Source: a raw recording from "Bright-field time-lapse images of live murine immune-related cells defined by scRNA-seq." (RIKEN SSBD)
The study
The depositors filmed single live mouse cells, then isolated each with an automated cell picker and profiled it by single-cell RNA sequencing, which gave the cell its type. One set covers three cell lines (T cell, leukemia, hematopoietic progenitor); the other covers primary CD4+ T, CD8+ T and B cells from blood.

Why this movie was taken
It is one of many recordings in a collection pairing label-free images with sequencing-defined cell types, and was not chosen for a particular event. It shows one cell typed as the leukemia line, imaged in a mixture of the three lines (inferred from the file name). Greyscale bright field, 20x objective, one focal plane; brightness is optical contrast and depends on focus, not a reporter. 30 frames, 1 min apart, 0 to 29 min. The field is 32 x 32 µm, enlarged 4x to 0.08 µm per pixel, with fixed contrast and no frames dropped or averaged. The crop appears re-centred on the cell in each frame (inferred), so travel across the dish cannot be read. No treatment, stimulus or control is recorded; medium, temperature and substrate are unknown.

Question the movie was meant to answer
What do the outline, surface and internal texture of a live leukemia-line cell look like in bright field, and do they change over 29 min?

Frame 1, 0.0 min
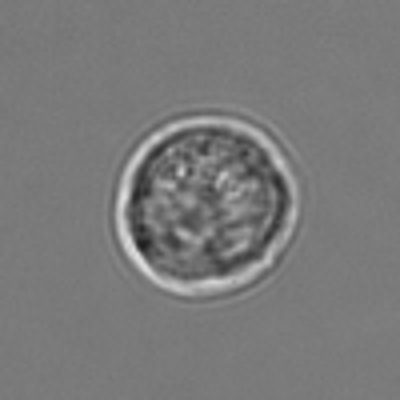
This is a single mouse leukemia-line cell, a blood-lineage cell; most such lines grow unattached or only loosely attached. Beneath its plasma membrane lies a thin actomyosin cortex, whose tension pulls an unattached cell toward a sphere and whose local weakening or remodelling lets the surface bulge, ruffle or fold. In proliferating leukemic blasts generally, a large nucleus fills much of the cell, with mitochondria, vesicles and other organelles packed into the remaining cytoplasm. With no stimulus recorded, the movie probes baseline behaviour: how steady the cortex is and how much the interior rearranges over half an hour.

At the start the cell appears intact, nearly round and about 14 µm across, with a continuous, sharp boundary, the shape expected if cortical tension dominates, though tension itself is not reported here. The outline is not uniform: one flank carries a small angular corner beside a flattened stretch, which could be a shallow protrusion, a membrane fold or the trace of an earlier contact. No large bleb, spreading lamella or cleavage furrow is present. The interior is densely granular, as expected of organelle-rich cytoplasm lying over and around a nucleus, but no nuclear envelope can be traced with confidence; the fine grains depend partly on focus, so individual organelles cannot be named. Roundness alone does not establish mitosis, and the intact edge argues against gross lysis.

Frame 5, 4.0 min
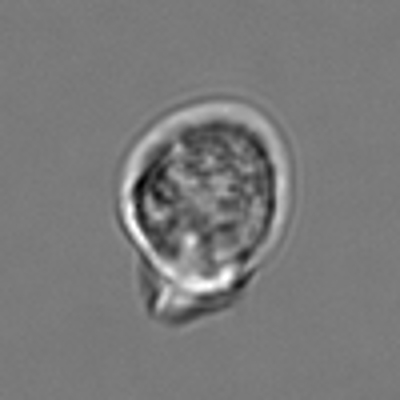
The cell breaks its round symmetry and becomes polarised within about two minutes, so the near-sphere at the start was not a fixed resting state. A small spike breaks the edge at 1 min. By 2 min the body is an oval of roughly 16 by 12 µm, with a faint, ragged fan spreading several micrometres from the pole that bore the spike. Such thin, organelle-poor veils are usually sheets of branched actin pushing the membrane out, while cortical tension elsewhere probably narrows the body.

The protrusion persists neither in form nor in place. At 3 min a blurred lobe, with a faint veil reaching several micrometres beyond it, sits on a flank about 90° round from the 2 min fan. A smooth, clear crescent runs along the adjoining pole, across the cell from where the fan stood, and separates granular interior from membrane; it may be a shallow bleb or cytoplasm cleared of organelles. By 4 min the body is rounder and a sharply folded ruffle hangs near the 2 min pole again. Probably one sheet collapsed and others formed, but the cell may also have rolled, bringing protrusions in and out of focus. Membrane elsewhere stays continuous, favouring active remodelling over lysis.

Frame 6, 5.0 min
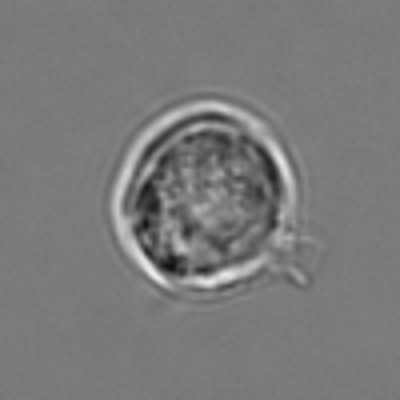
The cell withdraws its folded ruffle, or carries it out of view, and again shows an organelle-free cap along the opposite side. A smooth crescent, roughly 1.5 µm deep and spanning more than a quarter of the circumference, lies between the outer membrane and a sharp inner arc that holds back the granules. That double contour could be a broad, shallow bleb: cytoplasmic pressure lifts membrane off the cortex, and fluid enters faster than organelles, with the inner arc perhaps being the old cortex. The crescent lies on much the same side as the one at 3 min, so a more lasting organelle-poor margin, lost to focus at 4 min, is as likely; a membrane fold seen edge-on, or the optical fringe of the cell edge, could add to it.

Where the ruffle hung, the edge is smooth again. A smaller tuft with thin, finger-like projections sits about 65° farther round the flank, probably the same protrusive region after partial collapse or a new one. Its shift, with the rearranged granules, could reflect remodelling or the cell rolling; one-minute sampling cannot separate them. The body stays nearly round and intact.

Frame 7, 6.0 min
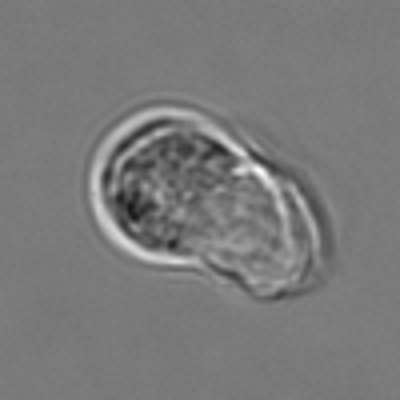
The cell polarises again, this time by extending much of its body into a broad front. Within a minute it stretches from nearly round to about 20 µm long, and a broad lobe now occupies the flank that carried the finger-like tuft. This fits actin pushing the membrane out there while cortical contraction squeezes cytoplasm into it. The lobe is finely textured and lacks the rear's strong rim, so it is probably thinner and flatter. A membrane veil or fold extends about 2 µm beyond its inner contour.

The rear stays rounded and keeps the dark granules and the clear crescent. Because the crescent still faces away from the protrusive flank, rolling is a less likely explanation for this change. Its persistence makes a stable organelle-poor rear cap a fair alternative to a transient bleb, which in other cells swells within tens of seconds (PMC9337749). Kinks where lobe meets body suggest a contractile neck, but the unequal halves and lack of a deep two-sided furrow do not support division.

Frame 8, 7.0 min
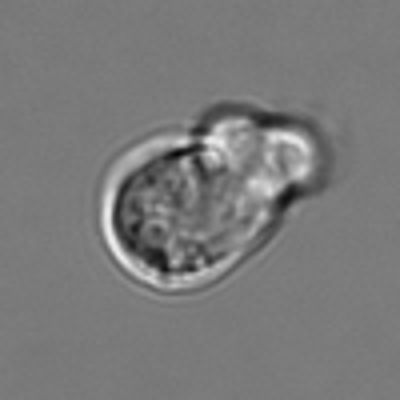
The cell replaces its broad, flat front with a compact cluster of rounded lobes, while staying polarised and about 19 µm long. Two prominent knobs, each roughly 3 to 4 µm across, now crowd one pole, and the flank beneath the former lobe has smoothed into the oval body. Probably the thin sheet retracted and crumpled into thick ruffles; pressure-driven blebs are the main alternative. The knobs' reversed edge contrast suggests they sit at a different height from the body, perhaps lifted off the substrate.

The front and the dark granules have both shifted the same way around the cell, so the whole cell probably pivoted or rolled as it remodelled. The rear's double-contoured clear crescent is no longer distinct, which weakens the stable-cap idea, though tilting could hide it. A ring about 2 µm wide near the rear granules may be a vacuole or a defocused granule. The dent at the lobes' base is no convincing cleavage furrow.

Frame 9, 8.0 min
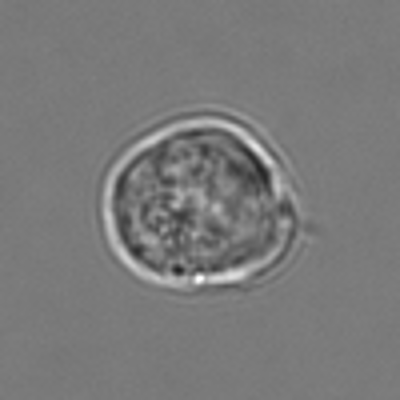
The cell pulls in its lobes and rounds up within a minute, losing most of its outward polarity. From about 19 µm long with two knobs at one pole, it shortens to an oval of roughly 14.5 by 13 µm bounded by a nearly continuous rim. Cortical tension probably drove cytoplasm from the lobes back into the body, which looks broader, as their actin support was dismantled. Part of a lobe could instead have rolled above or below the focal plane.

Retraction is not quite complete: a small notch and a faint wisp about 1–2 µm beyond the edge remain about 40° round from the former lobes, near the flank that led at 6 min. They are probably a membrane fold or a retraction fibre. The dent at the lobes' base has gone, further evidence against cleavage.

The rear's dark granule cluster has broken up and the ring is no longer recognisable, which fits organelle mixing or rolling and argues against a large, stable vacuole. The intact rim after such a large shape change favours reversible cortical remodelling over lysis.

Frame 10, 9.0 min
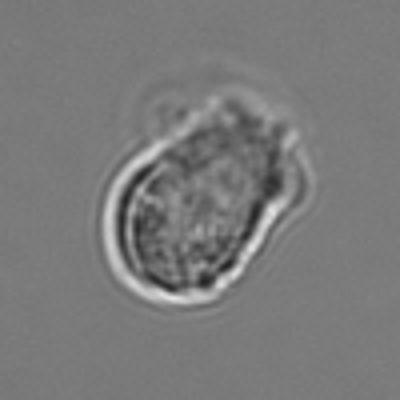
The cell polarises again within a minute of rounding up, so the sphere was a brief pause between protrusive episodes. It stretches to about 17–18 µm long and 12 µm wide, and its rim breaks into a ragged, ruffled front at one pole. A faint veil reaches about 3 µm beyond the front, probably thin, branched-actin membrane partly out of focus. A smooth side lobe swells near the earlier notch, perhaps from the same protrusive region, while the flank below it straightens and dents inward, as cortical contraction pushing cytoplasm forward would do.

The double-contoured clear crescent, about 1.5 µm deep, reappears along the rear and one side, roughly opposite the ruffles. A similar crescent also lined the nearly round cell at 5 min, so it recurs without being tied to elongation; tilting could have hidden a lasting cap at 7–8 min. Rolling may also have contributed to the granules' rearrangement. The smooth, continuous rear rim still favours remodelling over lysis.

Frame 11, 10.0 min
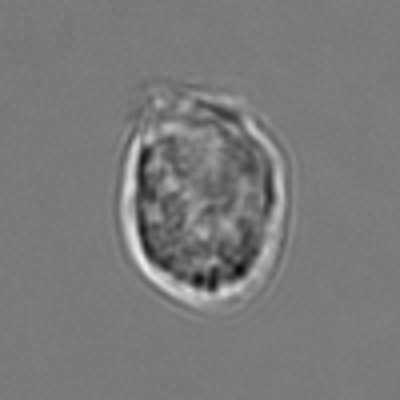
The cell keeps its polarity but reorganises its front, staying about 17 µm long and 12–13 µm wide instead of rounding up as it did at 8 min. The side lobe and dented flank have smoothed into the oval body. The ragged veil has given way to a compact cap, a few micrometres deep, with a folded edge and few granules. Probably the actin sheet partly collapsed and folded back while cortical tension drew the lobe in.

The long axis has swung by roughly 40°, so the cell either pivoted or built its new front beside the old one. Several dark granules, each about 1 µm, now sit against the rear membrane, and the clear rear crescent is gone. Its absence from a still-polarised cell shows that the cap is no constant part of polarity; a transient bleb that refilled, or a fold tilted out of view, fits. Organelles crowding the rear behind a clearer front resembles migrating leukocytes in general, but actual migration cannot be read here.

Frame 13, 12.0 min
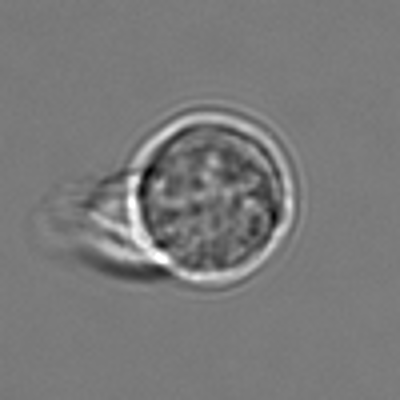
The cell separates two behaviours that had seemed linked: its body rounds up while a thin protrusion spreads. By 11 min the oval has become nearly a sphere, about 13–14 µm across, probably drawn in by cortical tension. Yet a very faint veil reaches about 6 µm beyond the former front, and dark granules still crowd the opposite side. Polarity can therefore survive rounding, as in chronic lymphocytic leukemia cells, where some spherical cells still carry front and rear markers at opposite poles (PMC7010256).

By 12 min a ribbed, folded fan extends about 8 µm from a flank roughly 90° away. The body's rim stays continuous behind it and granules stay out, fitting a thin, actin-supported sheet rather than a cytoplasm-filled lobe. The most prominent dark granule, if the same one, shifts only about 30° in that direction, so turning would explain part of the swing, and a new sheet may have formed.

A clear crescent lies on the veil side at 11 min, then away from the fan at 12 min, so it is not a fixed rear structure.

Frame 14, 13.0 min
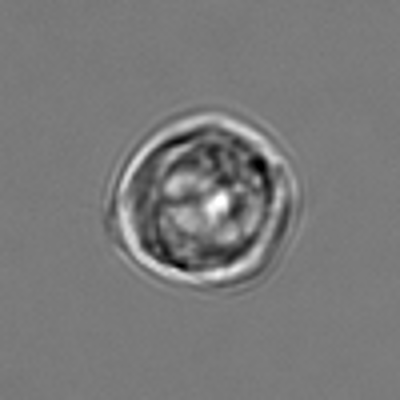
The cell loses its 8 µm fan from the outline within a minute and is again nearly round, about 13–14 µm across. Either it dismantled the sheet's actin and drew the membrane back, or it rolled so that the fan now lies above or below the body. Only low folds, about 1 µm high, remain on two opposite flanks, and slight corners in the otherwise continuous rim suggest that cortical tension is still uneven.

The interior changes just as abruptly. Fine, even granularity gives way to several patches about 1–2 µm wide, within a rounded, off-centre region roughly 9 µm across. Its curved border could be part of the nuclear envelope, with a cytoplasmic crescent 2–3 µm deep beside it on the former fan side. However, a folded fan overlying the body could act as a lens and produce the same patches, as could a focus change, so they cannot be called chromatin or vacuoles. The intact rim still argues against gross lysis.

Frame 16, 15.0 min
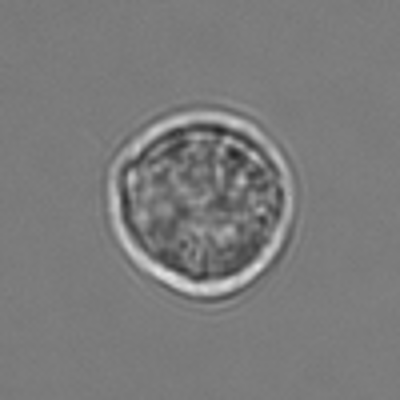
The cell throws out a folded protrusion and loses it from view again, all within two minutes. At 14 min it is a teardrop about 20 µm long, its flank tapering into a pleated tuft about 5 µm long, on roughly the side that bore the 12 min fan. One pleat runs several micrometres back across the body, so the sheet is probably anchored well behind the edge. By 15 min the cell is a smooth sphere about 14 µm across, with only a slight corner and perhaps a faint strand outside it where the tuft stood.

The coarse patches vanish as the tuft appears, which supports the suggestion that an overlying fan or focus change produced them, and weakens the nuclear-envelope reading. The fan may have tilted over the body and back; rapid turnover is also likely, since free-standing actin sheets in HL-60 leukemia-derived cells last only about a minute (PMC5614560). At 15 min the fine texture shows no such patches, slightly favouring real retraction this time. Dark granules lie toward the far side, at 14 min about 120° round from the tuft, so some internal asymmetry may outlast the rounding.

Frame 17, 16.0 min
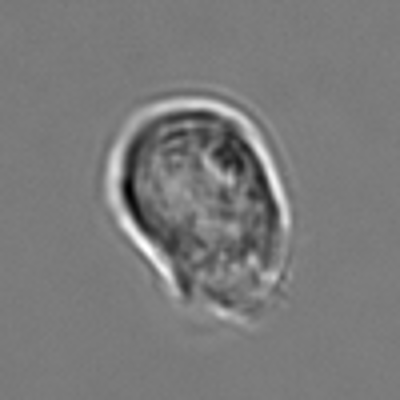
The cell polarises again within a minute, stretching from a 14 µm sphere to a pear about 19 µm long and 13 µm wide, but toward a different side. The narrowing, ragged front lies roughly opposite the corner left by the 14 min tuft, near a slight inward kink in the rim at 15 min. Granular cytoplasm fills much of this front, so it is more than a thin sheet: contraction along the straightened flanks probably squeezed contents forward, while actin pushed out the folded tip and a faint veil beyond it.

The dark granule cluster, if the same one, lies near its 14 min position, which favours a newly built front over whole-cell turning, though tilting could still contribute. Internal asymmetry, if it outlasted the rounding, therefore did not dictate where the next front formed. The rim gap beside the front is probably thin or defocused membrane; no granules spill out, so lysis remains unlikely.

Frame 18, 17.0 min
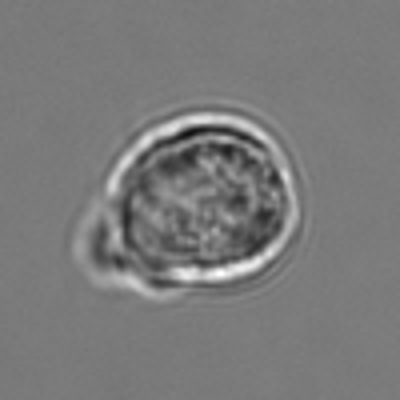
The cell pulls its granule-filled front back into the body and carries a clearer, folded lobe about 75° round the edge. The body shortens to an oval of roughly 14.5 by 12.5 µm, and a continuous rim now closes most of the former front, supporting the view that the 16 min gap was thin or defocused membrane. Cortical tension probably returned cytoplasm to the body, while a hood 3–4 µm deep remained or formed beside it. Sharp body contours behind this hood exclude most granules, favouring a folded actin sheet over the earlier cytoplasm-filled front; a bleb is also possible.

The faint rear arc sharpens into a clear crescent about 1.5 µm deep but stays on much the same side, which argues against simple rotation. The compact dark cluster, however, is no longer recognisable, with dark granules now scattered along the edge away from the hood. Remodelling combined with tilting therefore fits best.

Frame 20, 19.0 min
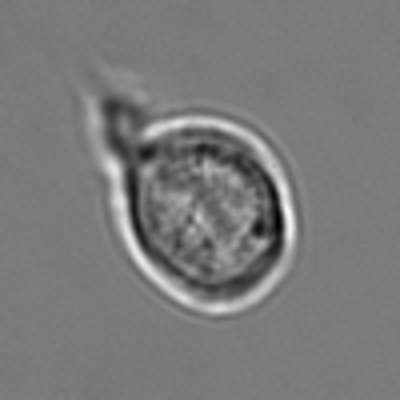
The cell replaces its hood with a narrow, folded protrusion while keeping its body compact. By 18 min the hood has left the outline and the body, about 15 by 13 µm, has drawn to a corner roughly 65° farther round, trailing very faint strands. By 19 min that same corner has become a pleated, tapering tuft reaching about 8 µm, including its faint tip. Probably actin extended or unfolded this sheet, though a fold tilting into focus would look similar.

Two dark granules about 1 µm wide, one at the tuft's base and one across the cell, can probably be matched between 18 and 19 min. Both shift about 10–20° the same way around the body, and the tuft shifts by about the same amount, so modest turning is likely, but in-plane turning cannot explain the tuft's emergence.

A clear crescent up to about 2 µm deep now lies opposite the tuft, perhaps where contraction has drawn granular cytoplasm away from the membrane. The intact rim again argues against lysis.

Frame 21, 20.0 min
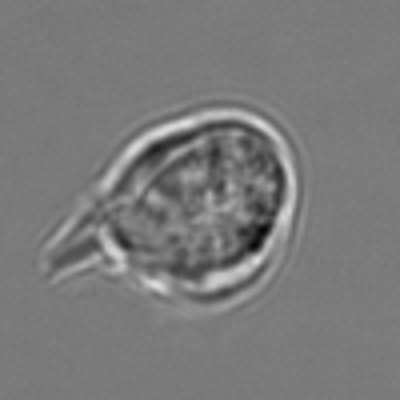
The cell sets up a new polarity axis within the minute. Its body tapers to a neck, and a protrusion about 6 µm long and 3 µm wide extends from it, bringing the whole cell to about 21–22 µm. The old tuft has left the outline, and this projection sits about 70° farther round. Its two nearly parallel edges and lack of granules suggest a folded or rolled actin sheet, with contraction at its base perhaps helping to keep organelles out. A stiff, uropod-like tail is possible, so leading and trailing ends cannot be assigned.

The dark patch on the far side, if it is the 19 min granule, has shifted about 15–20° the opposite way, so simple in-plane turning does not fit. Regrowth or tilting remains possible.

A clear crescent about 2 µm deep now borders the flank beside the neck, while a faint outer contour stands off the body on the other flank, probably a veil or shallow bleb. Organelle-poor margins can therefore form at several sites at once. Granules stay inside, again arguing against lysis.

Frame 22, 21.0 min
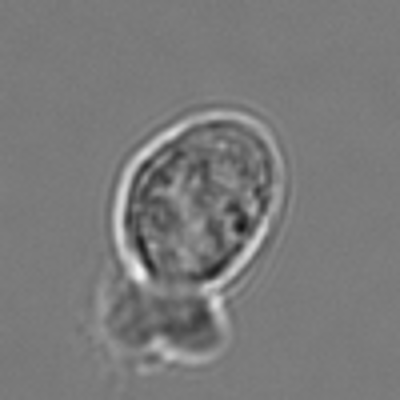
The cell swaps its narrow projection for a broad, two-lobed front, keeping its polarity and overall length of about 21 µm. The new front, about 10 µm wide and 6–7 µm deep, lies roughly 50° round the edge, near one end of the flank where a faint outer contour stood at 20 min; that veil or bleb may have been its start. The dark granule, if the same one, has barely moved around the body, so regrowth fits better than simple turning, though tilting or unfolding remains possible. The stiff-tail idea now looks weak.

The front holds mottled, granule-poor material behind a notched, folded margin. The body's strong rim stops at both sides of a neck about 6 µm wide, so cytoplasm may flow through while contraction there holds back larger organelles. Actin probably drives the spreading, with bleb pressure possibly contributing. Although the neck is pinched on both sides, the lobe's sudden appearance and thin look argue against cytokinesis. The clear crescent beside the old neck has narrowed to a thin margin.

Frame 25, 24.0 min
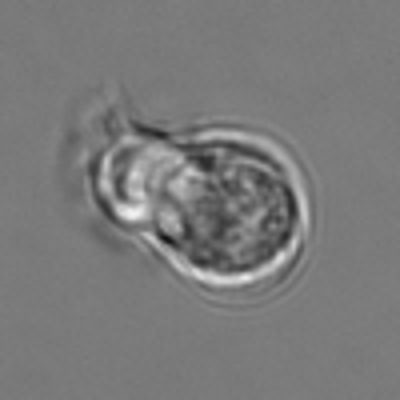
The cell probably keeps one protrusive region throughout this interval, reshaping it repeatedly while the body turns. By 22 min the pinched, two-lobed front has become a smooth, finely grained bulge broadly continuous with the body, confirming that the neck was not cytokinesis. Contraction may have relaxed at its base, letting cytoplasm mix. By 23 min the body is a 13 µm sphere and the front is a ragged, pleated fan with a short spike at its edge, fitting renewed actin-driven spreading.

By 24 min the front is a compact lobe about 5–6 µm across, with nested folds and a faint veil beyond. Its reversed contrast suggests it lies at another height, perhaps lifted or curled.

From 22 to 24 min the front swings about 80°, and a dark granule beside it, if the same one, swings similarly. Turning therefore explains this shift better than new fronts at each site. A clear crescent, about 1.5 µm deep, returns on one flank, and the body's rim still argues against lysis.

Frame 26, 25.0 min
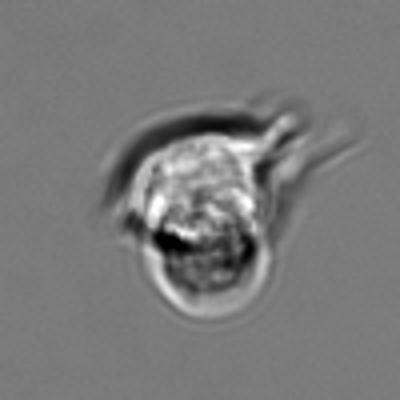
The cell probably tips partly out of the focal plane as it remodels, setting its two halves at different heights. One half keeps its usual strong rim around dark granules, while the other half, which carries the protrusions, reverses contrast, with a bright interior inside a broad dark outer band. Granular texture fills both halves, so the reversed half is not just a thin sheet. Either the body itself has tilted, or contraction has squeezed contents into a raised lobe. The projected body, about 15 µm long and only 10–11 µm wide, fits tilting or elongation.

The compact folded lobe is gone from its former side. Two strand-like projections, roughly 4 and 7 µm long, now leave a flank about 120° away, with a faint veil beside them, probably pleats of an actin-supported sheet. No granule can be matched, so turning and regrowth remain unresolved.

Dark wedges on both sides of the waist lie where focus reverses, so they are poor evidence for a cleavage furrow. A clear crescent, up to about 2 µm deep, borders the in-focus end.

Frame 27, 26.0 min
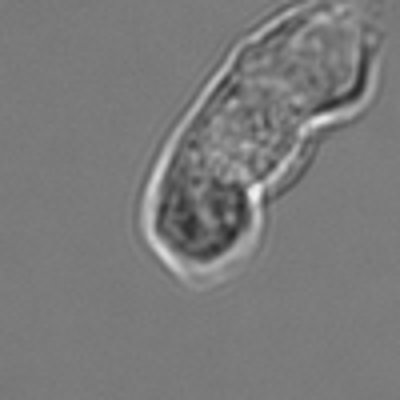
The cell stretches into its longest, most fully polarised shape so far, at least 25 µm long and mostly 8–10 µm wide, with its front reaching the field edge. Granular cytoplasm runs into the front, so this is whole-body elongation, probably cortical contraction squeezing contents forward as actin or bleb pressure expands the front. If roughly cylindrical, the visible part needs about the same volume as the earlier 14 µm sphere, but about a fifth more surface, which unfolding ruffles could supply.

The reversed half seen at 25 min has probably laid down into focus, so part of this lengthening may be untilting. Dark granules still crowd the opposite end, with a clear margin up to about 2 µm deep, fitting a contracted rear.

Two notches scallop one flank while the other stays smooth, more like local contractile bands or folds than a cleavage furrow. A second cell touching the front cannot be excluded, but no clear dividing membrane appears.

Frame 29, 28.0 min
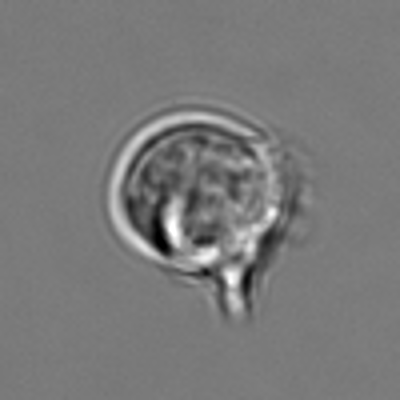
The cell reverses its extreme elongation by 27 min, pulling the granule-filled front back into one body about 15 µm across. Cortical contraction probably drove this return while excess membrane gathered into the ruffles at the former front pole. The recovered single body makes a second touching cell at 26 min less likely and further weakens cleavage, although the front had left the field.

By 28 min the body is nearly round and about 13 µm across, but protrusion continues. A stalk about 4 µm long and 2 µm wide projects roughly 120° from the 26 min front, with a faint veil reaching about 3 µm from the flank between them. Regrowth or turning could explain the shift.

A sharp fold about 5 µm long now crosses the body near the stalk, probably a pleat of membrane lying above or below it; a deep surface groove is possible. Coarser internal patches accompany it, so they may again be optical. The rim looks weak beside the veil, but no granules escape, arguing against lysis.

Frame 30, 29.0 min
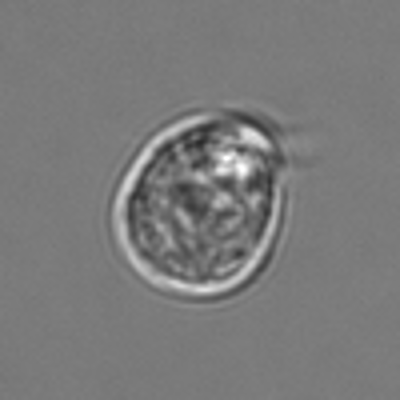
The cell takes its stalk out of the outline and ends the movie compact, about 14.5 by 13 µm, with protrusive activity still visible at one edge. A granule-poor cap about 2 µm deep now bulges there, with faint strands reaching roughly 4 µm beyond it. It sits about 100° or more round from the old stalk but beside the end of the 28 min veil, so that veil may have folded into it. Retraction plus local remodelling therefore fits, though turning or tilting could also have moved the stalk. The cap's inner arc suits either a ruffle or a shallow bleb.

The sharp fold is gone and finer granules show again over much of the body, favouring an overlying pleat over a lasting groove. Bright patches beneath the cap may be folded membrane or vesicles.

The rim has closed where the veil weakened it, again arguing against lysis. Over 29 min, the cell repeatedly polarised and rounded up without visibly dividing, fitting reversible actomyosin remodelling, though the mechanism was not measured.

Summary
This leukemia-line cell behaves as an organelle-packed body whose surface keeps breaking symmetry. Probably, cortical actomyosin tension rounds it, while actin assembly, perhaps helped by bleb pressure, pushes out veils, ruffles and lobes; neither was labelled. The cell began nearly round, about 14 µm across (0 min), and polarised within two minutes. It stretched to about 19–20 µm with a broad, then knobbed front (6–7 min), and rounded by 8 min. Similar cycles followed: an oval (9–10 min), a near-sphere with a veil (11 min), a fan (12 min), a tuft (14 min), a smooth sphere (15 min) and a granule-filled front (16 min). A folded tuft (19 min) and narrow projection (20 min) gave way to a two-lobed front behind a neck (21 min), which merged into the body by 22 min. The longest shape, at least 25 µm (26 min), shortened to about 15 µm by 27 min. The cell ended compact with a small cap (29 min), without visible division or lysis.

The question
Partly answered. The outline clearly changes, often within a minute: it is near-spherical at 0, 15 and 28 min, necked and lobed at 21 min, and strongly elongated at 26 min. The surface alternates between a smooth rim (15 min) and veils, pleats or lobes (12, 14, 19 and 21 min), with clear crescents at 5, 9, 17 and 20 min. The internal texture is granular and its pattern is almost wholly reshuffled each minute: after the best in-plane rotation, successive interiors correlate by only 0.1–0.3, against 0.8–1.0 in a leukemia-line cell from the same collection that stayed round. Rigid in-plane turning alone therefore cannot explain it, but one focal plane cannot separate organelle movement from rolling, tilting or overlying folds, which probably also give the coarse patches at 13 and 28 min. No nucleus was traced securely. One cell cannot define the leukemia line: of three others examined, one stayed a sphere for 29 min and two kept polarised, ruffled shapes, so variation within the line is wide.

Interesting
1. The cell alternates between compact and polarised shapes every few minutes, with no recorded stimulus. This could reflect an excitable cortex or incomplete adhesion. I am confident of the alternation, but not of any regular period or cause. In HL-60 leukemia-derived cells, free-standing actin sheets last about a minute (PMC5614560), so protrusions in successive frames here may often be different ones. Imaging many cells every few seconds with actin and myosin reporters, with and without Arp2/3 or myosin II inhibition, would test this.

2. Granules enter some fronts (16 and 26 min) but appear scarce in others (12 and 21 min). The cell may use both thin actin sheets and cytoplasm-filled lobes, with a contractile neck perhaps holding back organelles at 21 min. Confidence is moderate, because focus affects granule visibility. Volumetric imaging of membrane, actin and mitochondria would distinguish these fronts.

3. Clear crescents form at changing sites, sometimes opposite a protrusion (9 and 19 min), sometimes beside one (20 min), though those at 3, 5 and 6 min share a side. They could be shallow blebs, organelle-poor cortex or edge-on folds. The round comparison cell shows fainter inner contours at similar spacing, so edge fringe may contribute to the thinnest ones. Their recurrence is fairly certain, their identity is not. Simultaneous membrane and cortical-actin labels would show whether membrane detaches.

